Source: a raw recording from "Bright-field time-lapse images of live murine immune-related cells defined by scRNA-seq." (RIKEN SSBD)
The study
The depositors filmed single live mouse cells in bright field, then isolated each with an automated cell picker and profiled it by single-cell RNA sequencing, which gave its type. One set covers three cell lines (T cell, leukemia, hematopoietic progenitor); another covers primary blood CD4+ T, CD8+ T and B cells.

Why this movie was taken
It is one of many recordings in a collection pairing label-free images with a sequencing-defined cell type; it was not chosen for a particular event and may be uneventful. It shows one cell assigned to the leukemia line, from the three-line set, apparently imaged as a mixture (inferred from the file name). Greyscale transmitted light, one focal plane, 20x objective; brightness is optical contrast and depends on focus, not a reporter. 30 frames, 1 min apart, 0 to 29 min. The field is 32 x 32 µm, enlarged 4x to 0.08 µm per pixel, with fixed contrast. The crop appears re-centred on the cell in each frame (inferred), so travel across the dish cannot be read. No treatment or control is recorded; medium, temperature and substrate are unknown.

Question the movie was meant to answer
No specific question is recorded; what do the outline, protrusions and visible interior of this cell do, if anything, over 29 min?

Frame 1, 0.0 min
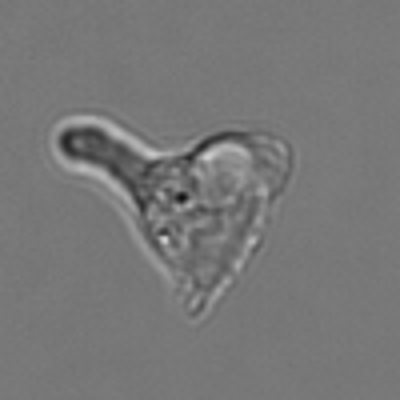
This is a single mouse leukemia-line cell, identified later by its RNA. Contrast comes from refraction at its membrane and organelles, so its actin and myosin are not seen directly. In other motile leukocytes, actin polymerization pushes out thin sheets at the front, while myosin II contracts the cortex and often gathers the rear into a rounded tail, the uropod. With no treatment recorded, the movie probes how this cell spontaneously holds or remodels its shape over 29 minutes.

The cell begins strongly polarized. Its shape is only weak evidence for attachment, since some leukemia cells polarize spontaneously in culture (PMC7010256). Its body is a wedge about 19 µm across including the process, narrowing to a pointed corner that may be an adhesion site. From one shoulder it extends a blunt, smooth process, roughly 7 µm long and 3 µm wide, whose strong edge contrast suggests that it is thicker than the body or raised off the substrate. The opposite shoulder carries a faint, low-contrast lobe, probably a thin lamella. Beside it lies a smooth rounded body, possibly the nucleus or a large vacuole; granules, likely vesicles or lysosomes, crowd toward the process. In other leukocytes lysosomes move toward the uropod (PMC8184920), so that layout would fit a rear, but a single frame cannot tell a retracting tail from an advancing pseudopod.

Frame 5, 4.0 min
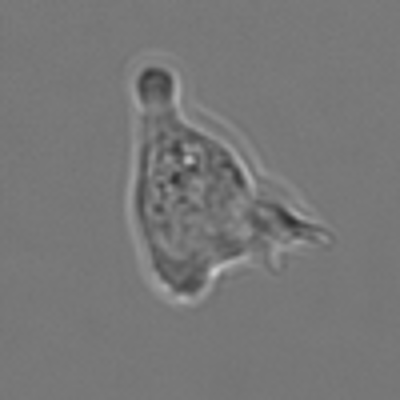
The cell keeps one end stable while constantly rebuilding the other, which favours the uropod reading: the blunt process is probably the rear and the opposite side the active front. The process stays smooth and free of visible granules as it shortens steadily from about 7 µm to a 3 µm knob, with the granules still gathered near its base. Myosin II contraction drawing the tail into the body would fit this.

The front changes form every minute, from a ragged taper to a broad, spiky, ruffled edge by 2 min, then a smooth, dark bulge on one flank at 3 min. By 4 min a branched, pointed protrusion extends from that flank beside a separate blunt lobe. The ruffles suggest actin-driven protrusion; the bulge could be a pressure-driven bleb or a thick, folded ruffle. The axis also swings as the new protrusions form, so the cell may be turning, though its travel is hidden. The original pointed corner did not persist, so it was probably not a lasting adhesion.

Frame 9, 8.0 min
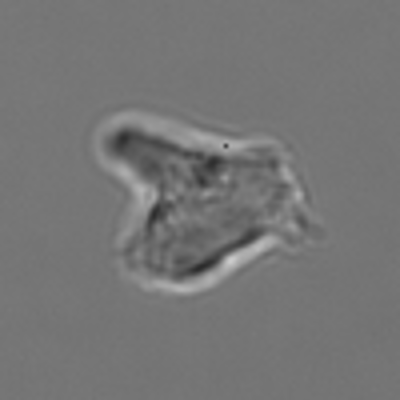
The cell keeps its front–rear polarity but goes from one dominant front to two competing ones. By 5 min the branched protrusion has been lost into a broad, smooth lobe with bright folds behind its edge. At 6 min the cell elongates behind a blunt, ruffled front opposite the knob, and by 7 min that front is a thick, dark, folded rim. These folds are probably actin-rich ruffles rolling back over the cell; closure into macropinosomes cannot be judged here. At 8 min a spiky edge about 7 µm wide faces a second, fainter lamella on the opposite flank, with smooth, strongly outlined edges between, probably cortex under tension.

The rear process is not simply retracting, as I suggested: it forms a bent neck at 5 min, a pinched knob at 6, and a broad stalk about 5 µm long by 8. Granules stay mostly between its base and the cell centre, which still fits a uropod that cycles between contraction and stretching.

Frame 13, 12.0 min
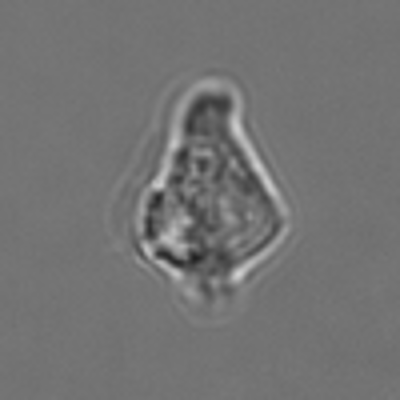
The cell settles the competition between its two fronts. By 9 min the second lamella has gone, leaving a smooth, rounded flank, while the other front pushes out as a lobed sheet opposite the rear process. In neutrophils, membrane tension raised by one protrusion inhibits actin assembly elsewhere and so limits secondary fronts (PMC4900667); that or competition for actin regulators is plausible here.

The winning front then narrows as the body contracts into a teardrop at 10 min and stretches into a spindle about 20 µm long at 11 min, with ruffles confined to its tip. Cortical contraction along the flanks probably drives this. By 12 min the cell widens again into a kite shape and its rear swings by about 35°. A faint lamella about 5 µm wide remains at the tip, while thick folds fill one flank. A faint second outline lies about 2–3 µm beyond those folds; it could be a thin sheet starting to spread there, or only an out-of-focus edge.

The rear tapers at 10 min and is a broad stalk again by 12, supporting a uropod that cycles. Rounded bodies, probably vesicles or vacuoles, lie near its base at 11 and 12 min, but one focal plane cannot show whether they formed from ruffles.

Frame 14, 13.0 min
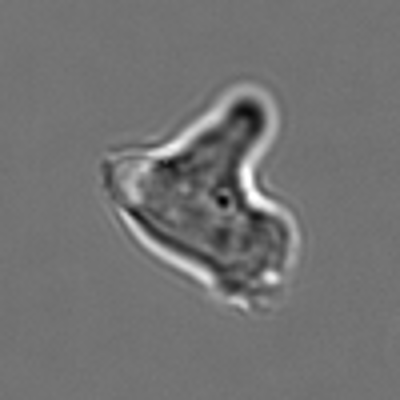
The cell splits its front again, so the competition I called settled at 12 min was only paused. Two protrusive ends now lie about 15 µm apart: a thin, fan-like lamella roughly 4 µm wide, and a blunt lobe with a ragged, folded tip. The lamella lies on the side where folds and a faint outer contour appeared at 12 min, so those were probably an early ruffle that spread. The ragged lobe may be the old tip lamella displaced sideways, but one-minute sampling cannot prove it.

The long edge between the fronts is smooth and nearly straight, probably cortex held taut as both ends pull. Its brighter outline is not evidence for this, because contrast rises over the whole cell in this minute, most likely through a focus change. The rear swings a further 20° or so and narrows to a smooth knob about 3 µm wide. The flank beside it bends sharply inward, which would fit myosin-driven contraction there.

A ringed, dark-centred body about 1 µm across, perhaps a vesicle or lipid droplet, stands out near this flank. A similar dark spot already lay near the base of the process in the first minutes, so it may be the same organelle in sharper focus.

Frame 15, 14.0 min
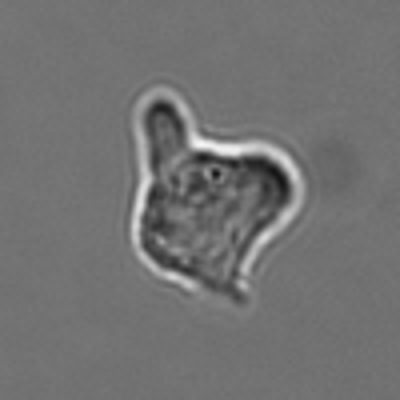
The cell withdraws both competing fronts within a minute while its rear swings by about 50°, so neither front wins this round. The fan-like lamella is gone, leaving a smooth, rounded flank, and the ragged lobe is reduced to a small pointed tip about 1.5 µm wide, perhaps a residual ruffle or a last attachment. Such a fast collapse probably means actin assembly dropped at both edges while cortical myosin pulled them in.

The rear process lengthens at the same time, from a knob to a smooth stalk about 5 µm long. Contraction may push cytoplasm into it, or the body may be moving away and stretching it. Granules stop near a curved boundary at its base. Their gathering behind the front fits a rear pole, but their absence from the stalk itself does not identify a uropod, since in other leukocytes lysosomes often enter it (PMC8184920). The shoulder beside it swells into a thick, smooth bulge, possibly pressure-driven.

The ringed body still lies on the side of the indented flank, so it is probably a lasting organelle or droplet rather than a brief focus effect.

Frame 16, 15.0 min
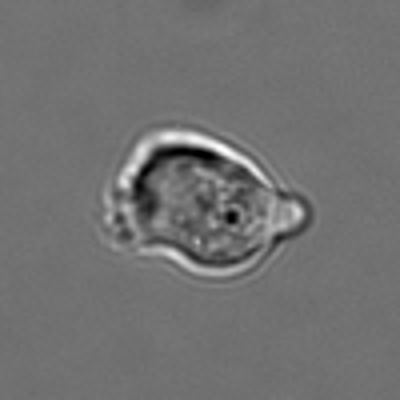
The cell restores a single front–rear axis, with a low, ruffled edge about 5 µm wide now opposite the rear knob, so the collapse at 14 min was a brief reset rather than a loss of polarity. Actin assembly has probably restarted at that edge, while contractile cortex keeps most of the two flanks smooth.

The whole axis lies at a very different angle, as if the cell had pivoted by about 120° within a minute. The knob is probably the same rear process: granules and the ringed body again lie near its base, behind a similar curved boundary. A new knob replacing a fully withdrawn stalk is still possible. An out-of-focus speck near the cell shifts by about 17 µm relative to it in the same minute; the cell may have travelled far, or the speck may simply be drifting.

The process shrinks from about 5 to 3 µm, which fits contraction, but its contrast has inverted, so it may have tilted out of focus and look foreshortened. A tilted, weakly attached rear could also make so quick a pivot easier.

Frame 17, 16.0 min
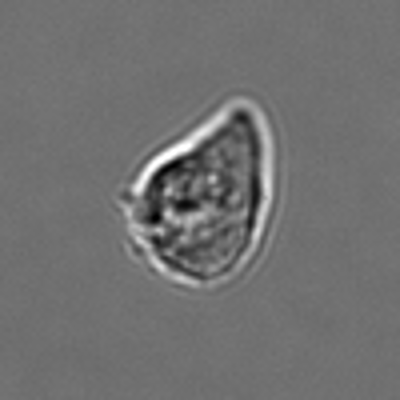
The cell takes its rear knob back into the body or reshapes it beyond recognition, so this is the first time the process has no clear counterpart. A broad, blunt taper now extends from one flank, making the cell about 15 µm long, with its long axis turned by about 70° from the previous one. It could be the old rear, swung round and merged with the body, or a new bulge filled as cortical contraction pushed cytoplasm sideways. It has no narrow neck or curved boundary at its base, so I would not call it a uropod yet, and my picture of one lasting rear is weakened.

The ruffled edge stays on the same side, but it is reduced to short folds and a spike about 1 µm long, so actin-driven protrusion probably continues weakly there. Smooth cortex surrounds the rest. The ringed body is no longer recognizable; an elongated dark body near the cell centre may be it, moved or out of focus.

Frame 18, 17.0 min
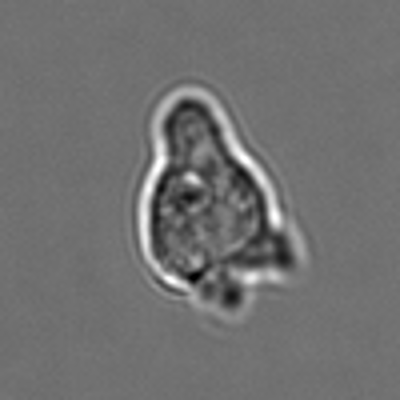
The cell rebuilds a clear front–rear axis within a minute, with protrusion returning in force nearly opposite a re-formed stalk. The broad taper has become a smooth, blunt process about 5 µm long and 4 µm wide, with a shallow neck. Coarse granules mostly stop at its base, where a dark-centred body with a bright cap also sits, probably the dark body seen at 16 min. This supports reading that taper as the old rear being reshaped, and revives the uropod picture I had weakened, though a new rear remains possible. Myosin-driven contraction at the neck would fit.

At the other end, the cell extends a wedge-shaped lobe and a smaller, irregular one, separated by a notch. Both have softer edges than the taut flanks, so they are probably thin or folded actin-driven protrusions, and the front is split again. The earlier ruffled flank is no longer identifiable; protrusion may have switched sites, or the body may have rotated.

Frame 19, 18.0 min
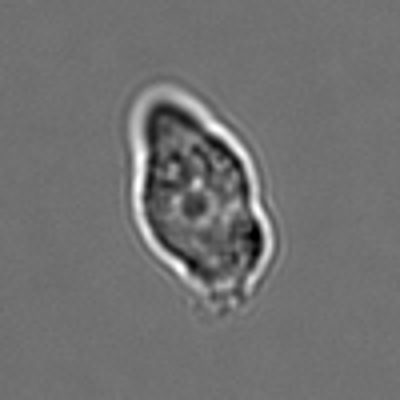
The cell resolves its split front into a single end while keeping its axis, so for the first time since the pivot at 15 min polarity carries over from one minute to the next with little turning. The wedge-shaped lobe is gone as a separate protrusion. In its place the flank has a smooth, strongly outlined bulge about 5 µm long with a dark rim, so the lobe was probably drawn in and rounded by cortical tension, though a pressure-driven bulge is also possible. Actin-driven protrusion now seems confined to a ragged, low-contrast fringe about 4 µm wide at the tip.

The rear stays opposite this fringe but loses much of its neck, becoming a broad taper with few coarse granules near its end. A uropod relaxing or being reabsorbed would fit, as would cytoplasm moving into it.

The dark-centred body now looks rounder, about 2 µm across, and lies nearer the cell centre. It may be a vacuole, or a nucleolus, but a focus shift could account for its apparent growth.

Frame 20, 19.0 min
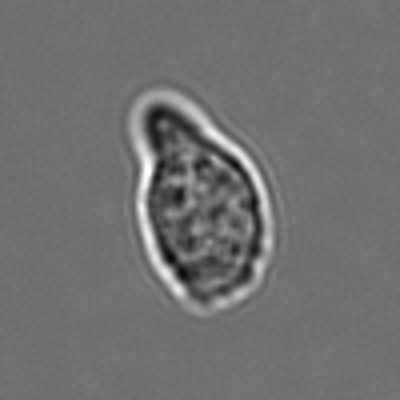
The cell keeps its front–rear axis for another minute while reshaping both ends, so its polarity is now steadier than during the earlier pivots. The ragged fringe has been replaced by a broad, blunt cap about 6 µm wide, with a low, scalloped edge and a curved fold behind it. The fringe was probably drawn in or filled with cytoplasm to make this thicker front; actin assembly may continue along the cap, but a bulge pushed out by pressure is also possible. The flank bulge has merged into one smooth curve, perhaps as cortical tension evened out.

At the rear, the flank pinches inward again and the taper becomes a blunt process about 4 µm long, with coarse granules mostly stopping near its base. The loss of its neck at 18 min was therefore brief rather than the start of reabsorption, which supports a uropod that cycles through contraction.

The large dark-centred body is no longer recognizable; a smaller dark spot nearer one flank may be it, moved or out of focus.

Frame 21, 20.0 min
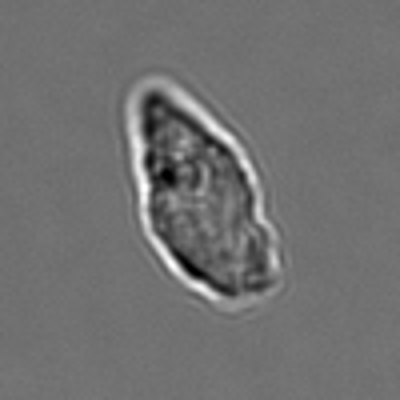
The cell keeps its front–rear axis for a third minute but shifts protrusion to one corner of the front, a sideways bias that could begin a turn. The broad cap gives way to a folded, softer-edged lobe about 5 µm long, set off from the flank by a shallow notch. Local actin assembly probably drives it, and its internal folds favour a ruffle over a smooth, pressure-driven bleb. The opposite side of the front is now smooth and strongly outlined, so protrusion there has probably stopped.

The rear loses its neck again, becoming a nearly straight-sided taper as the cell lengthens by about 2 µm, to about 19 µm. Relaxed contraction at the neck would fit, as would stretching between front and rear.

The small dark body stays beside the same flank, near the base of the rear, so it is probably a persistent organelle. Coarse granules lie mostly in the rear half, where texture is about twice as strong as in the front half. Organelles may have gathered rearward, as lysosomes do in other polarized leukocytes (PMC8184920), but a focus shift could contribute.

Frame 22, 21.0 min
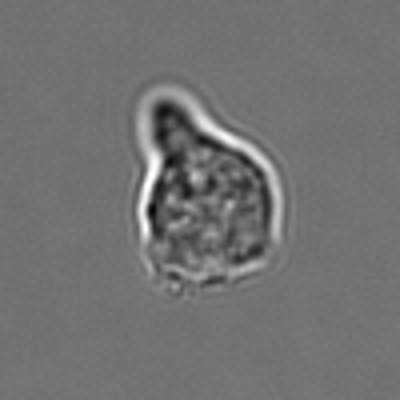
The cell reverses the sideways bias I described at 20 min: the corner lobe is gone, and protrusion now spans a broad front about 9 µm wide. The formerly smooth, quiet side of the front now carries the most obvious ruffles, so that site has probably resumed actin assembly. A thin, broken fringe reaches about 1–1.5 µm beyond a bright fold, which fits a thin lamella with small ruffles better than a smooth, pressure-driven bleb.

The rear re-forms its neck as a blunt process about 4–5 µm long and 3 µm wide, while the body shortens and rounds behind the front. Renewed myosin-driven contraction at the neck would fit, pushing cytoplasm forward, and this again supports a uropod that cycles while keeping its place.

Coarse granules spread further into the body but remain densest in its rear part, behind the process, and thin out toward the front. The rearward gathering at 20 min has therefore loosened rather than disappeared. The small dark body can no longer be singled out among them.

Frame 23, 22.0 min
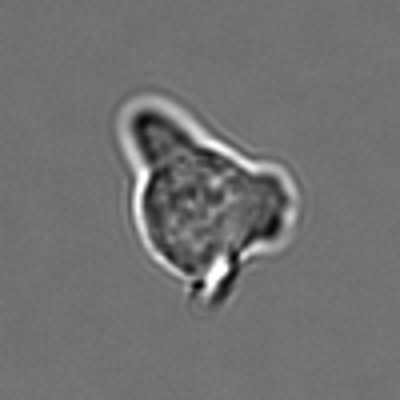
The cell breaks up its broad front within a minute, replacing it with a smooth side lobe and a compact, folded protrusion while keeping its rear. The lobe is about 5–6 µm wide, bulges about 3–4 µm from a previously smooth flank, and contains finer texture than the granule-filled body. Cytoplasm probably filled it faster than coarse organelles could follow, as in a pressure-driven bleb, but a thick, actin-driven pseudopod is also possible.

Beside it, the wide fringe has gone from most of the front, leaving smooth cortex and a high-contrast fold about 4–5 µm long. The fold probably formed as the thin lamella gathered into a steep ruffle, which would bend light strongly, though attached debris cannot be excluded.

The rear stays a blunt, granule-poor process about 4–5 µm long, with a broader base and a curved boundary again visible there. Its persistence while the front reorganizes supports the uropod reading.

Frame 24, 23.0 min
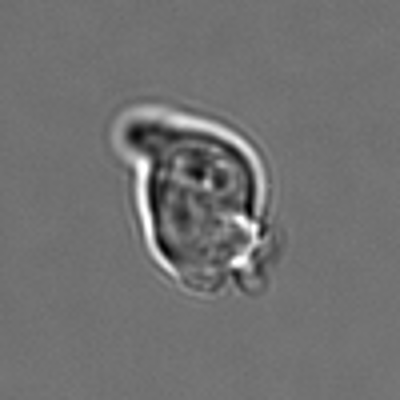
The cell reopens a broad ruffling front, so the compact fold at 22 min was a pause in spreading. Bright folds about 4 µm long now lie behind a faint, ragged fringe reaching about 2 µm outward, beside a separate low-contrast lobe about 3–4 µm wide. Actin assembly probably restarted there and spread the fold back into thin sheets, making attached debris less likely. The smooth side lobe is gone and its flank is evenly rounded. Withdrawal within a minute would fit a bleb pulled in by cortical myosin, but a pseudopod could also retract this fast.

The rear stays opposite the front but shortens to a bent knob about 2–3 µm long, with a tight inward bend on one side, consistent with renewed contraction of the uropod.

Two dark-centred bodies, each roughly 1–1.5 µm across, now stand out behind a curved boundary near the rear. They could be nucleoli inside a nucleus, or vacuoles; a focus shift may simply have revealed them.

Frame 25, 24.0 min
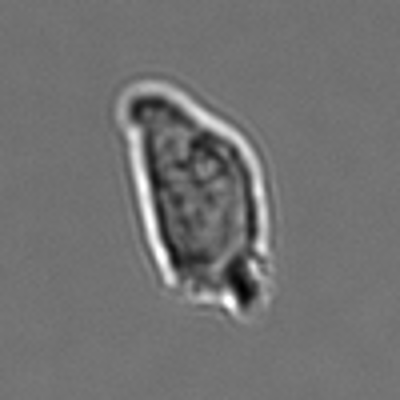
The cell lengthens along its existing axis, from about 16 to 19–20 µm, while its broad ruffling front gathers into one corner. The faint fringe and separate lobe of 23 min are largely gone, leaving a low, ragged edge and a dark, high-contrast projection about 3–4 µm long. The thin sheets probably folded into a thick ruffle, as at 22 min, so the front seems to alternate between spreading and folding. A pale oblique line just behind the projection may be the fold's base.

The rear unbends into a broad, blunt taper. One flank is now almost straight and the other only gently concave, which would fit relaxed contraction at the neck or stretching between the ends. Fine texture now reaches well into the taper and the curved boundary is lost, so the exclusion of organelles from the rear is not fixed.

The two dark-centred bodies are replaced by a dark ring with a pale centre, about 2 µm across. A focus shift could cause this reversal, so their identity stays open.

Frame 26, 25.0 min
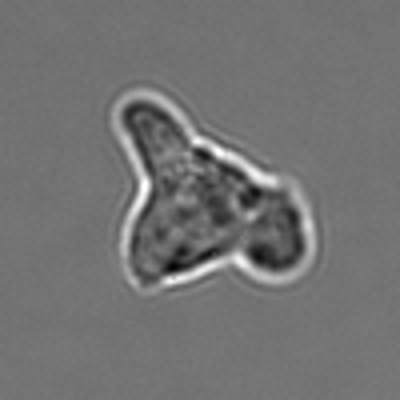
The cell swaps its ruffled front for two smooth, blunt lobes, taking a three-cornered shape in one minute. The larger lobe, about 6 µm wide at its base and 5 µm long, pushes out on the side of the dark projection seen at 24 min. It is finer-textured than the granule-filled body and sits beyond a notch and a pale line at its base. Cytoplasm probably filled it faster than coarse organelles could follow, as in a bleb, which grows within tens of seconds in other cells (PMC9337749), though a thick actin-driven pseudopod remains possible. The old ruffle may have filled to make it. The second lobe is a rounded corner of the body, and the taut, slightly concave edge between them shows no ruffles.

The rear re-forms as a stalk about 6 µm long, with its formerly straight flank now bent sharply inward and coarse granules again sparse beyond its base. Renewed contraction at this neck could have helped push cytoplasm into the front lobes. It is the returning neck in the same place that supports a cycling uropod; sparse granules are weaker evidence, since lysosomes can enter a uropod.

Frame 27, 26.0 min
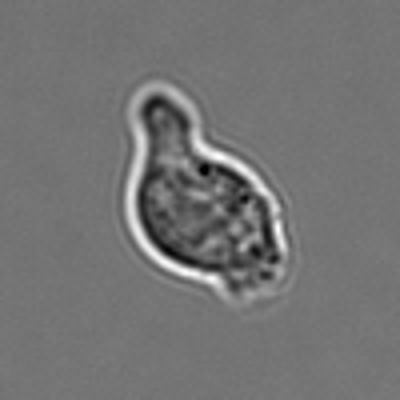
The cell returns to a single front-rear axis, taking in both smooth lobes within a minute and rounding its body into a smooth oval. Even cortical tension probably pulled them back and closed the notch between them. So brief a life fits blebs, but does not rule out pseudopods. Actin-driven protrusion now seems limited to a ragged, low-contrast fringe about 5 µm wide opposite the rear, near the base of the former larger lobe. Small dark bodies and folds reach into this front, so it is no longer the organelle-poor cytoplasm of the lobe.

The rear keeps its place as a stalk about 5 µm long, but its neck now bends inward on both sides, as a more complete ring of myosin contraction would produce. Its fixed place and tighter neck again fit a cycling uropod. Coarse granules still stop near its base, perhaps because the neck is too narrow for them. A compact dark body, under 1 µm across, sits at that base, where a dark patch lay at 25 min; it may be the same vesicle or droplet, now in sharper focus.

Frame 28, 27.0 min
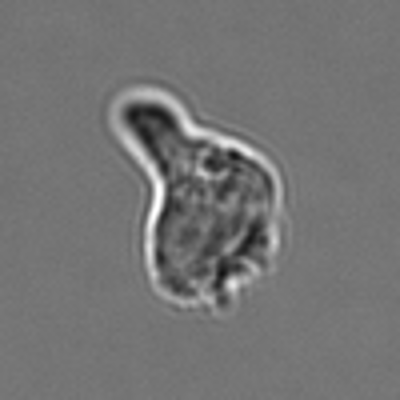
The cell reopens its front by spreading from an oval into a broad wedge, keeping its front-rear axis with only a slight turn. The narrow fringe of 26 min becomes a notched, ruffled edge about 7-8 µm wide, with a curved fold and a dark trough about 3 µm behind it and a small knob at the margin. Actin assembly has probably widened along this edge, with sheets folding back over the cell; the trough could be a cup between ruffles, but closure into a macropinosome is not shown. Beside it, a rounded corner with a softer outline extends the front, probably as a thinner part of the cell.

The rear stays a blunt stalk about 5 µm long, but one flank now slopes gently into the body, so the two-sided constriction has partly relaxed, as in earlier uropod cycles. Near its base, a dark-centred body about 1.5-2 µm across with a partial bright rim replaces the compact one; it may be the same organelle at another focus, or a vacuole.

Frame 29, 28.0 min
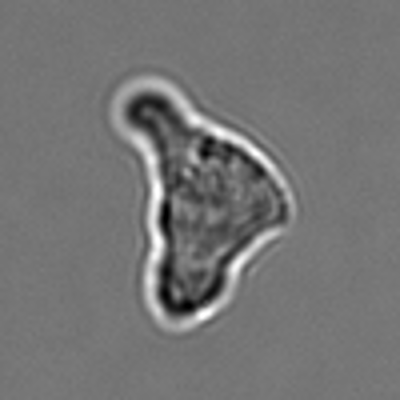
The cell replaces its ruffled front with a smooth, three-cornered outline, much as it did at 25 min, so spreading and collapse seem to recur on a scale of a minute or two, or faster than one-minute frames can resolve. The notched edge, fold and trough are gone. In their place, a taut, slightly concave edge about 6 µm long joins a pointed corner to a blunt lobe about 5 µm wide. Actin assembly there has probably dropped while cortical tension pulled the edge straight. The lobe grows from the soft corner I took for a thin region at 27 min; its strong dark rim now suggests that it has thickened, either as a pressure-filled bulge or a thick pseudopod.

The rear keeps its place as a rounded knob about 3–4 µm wide, still opposite the lobe, and the cell lengthens to about 18–19 µm. The lasting position of the knob fits a uropod; granules remain sparse in it. At its base, a pair of compact dark spots replaces the dark-centred body on the same flank, so this is probably a persistent organelle or cluster seen at a different focus.

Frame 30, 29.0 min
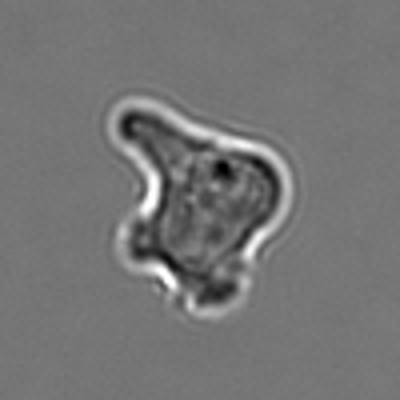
The cell ends the movie by splitting its front again while keeping its rear, so the single lobe of 28 min lasted no more than a minute or so. A folded lobe about 4 µm wide remains opposite the rear. A new knob about 3 µm wide juts from the formerly straight flank, with taut, indented cortex between them. Both have uneven interiors and the larger has a broken, softer margin, so actin-driven ruffles or thick pseudopods seem likelier than smooth blebs. A dark curved line at their bases separates them from the granular body, perhaps a fold or a limit to organelle entry.

The pointed corner has rounded into a smooth shoulder, probably under cortical tension. The rear is a tapered process about 5 µm long, with few coarse granules and a deeper bend on one flank, fitting renewed contraction. The paired spots near its base now appear as one compact body about 1.3 µm across, perhaps the same organelle refocused.

Overall, a cycling uropod with an unstable front remains the best reading, but hidden travel leaves migration unproven.

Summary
This leukemia-line cell stays polarized for most of 29 minutes, with a changeable front and a longer-lived, blunt rear. In other motile leukocytes, actin assembly pushes out the front and myosin II contracts the rear into a uropod; that is the likely machinery here, though neither protein is visible.

The rear shortens from about 7 to 3 µm by 4 min, then repeatedly necks, tapers and extends again. Coarse granules usually stop near its base and are densest in the rear part of the body. The front splits at 8 and 13 min and collapses at 14, as the rear swings by about 50°. At 15 min the axis lies about 120° away again. At 16 min the rear has no clear counterpart. By 17 min polarity returns, and the rear then holds a similar direction, within about 35°, to the end.

Meanwhile the front alternates between ruffled edges (21, 23, 27 min) and smooth or folded lobes (22, 25, 28, 29 min). Contraction may push cytoplasm forward, but rear necking and front lobes do not always coincide.

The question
Partly answered. The outline changes in nearly every frame, without lasting rounding or division. Protrusions form and vanish within one or two minutes at the front (compare 14, 19, 24 and 29 min), while a blunt rear process recurs from 0 to 29 min, with continuity uncertain at 15–16 min. Inside, granules are mostly sparse in that process, and dark or ringed bodies appear near its base (0, 14, 29 min), but focus changes, including a lasting rise in contrast at 13 min, prevent reliable tracking. The nucleus is not securely identified.

Another cell of this line, filmed in the same study, also carries a smooth knob. Thin threads trail from it and a spread sheet forms opposite, which supports reading the knob as a rear; a third cell rounds up but keeps ruffling. One T-line and one progenitor cell stayed more compact. These are single examples. The movie clearly shows spontaneous remodelling; it cannot show migration, because travel is hidden, or separate blebs from actin-driven pseudopods.

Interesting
1. Coarse granules gather behind the rear process but are mostly sparse inside it while its shape cycles (14, 25, 29 min), although finer texture enters at 24 min. In other leukocytes lysosomes enter the uropod itself (PMC8184920), so this exclusion is not a uropod hallmark; a contractile neck may act as a partial organelle barrier. Moderate confidence in the pattern, low in the cause. Test: label myosin II and lysosomes, then inhibit myosin with para-nitroblebbistatin, which is less phototoxic than blebbistatin.

2. The front swaps ruffles for smooth lobes within about a minute (21–22, 24–25, 27–28 min). The cell may switch between actin-driven and pressure-driven protrusion; blebs in other cells grow within tens of seconds (PMC9337749), too fast for these frames. High confidence in the shape change, low in the mechanism. Test: image F-actin and membrane every 1–2 seconds, with Arp2/3 or ROCK inhibition.

3. The axis swings by about 120° at 15 min, yet by 19 min the rear points much as it did at 14. A persistent cue or residual attachment could restore polarity, but no trailing thread is visible here, unlike in the other leukemia-line cells, and tilting or a tracking slip could mimic the swing. A speck also shifts about 17 µm relative to the cell in that minute. Low confidence. Test: check the uncropped field, then track a uropod marker, such as CD44 or ezrin, in three dimensions.

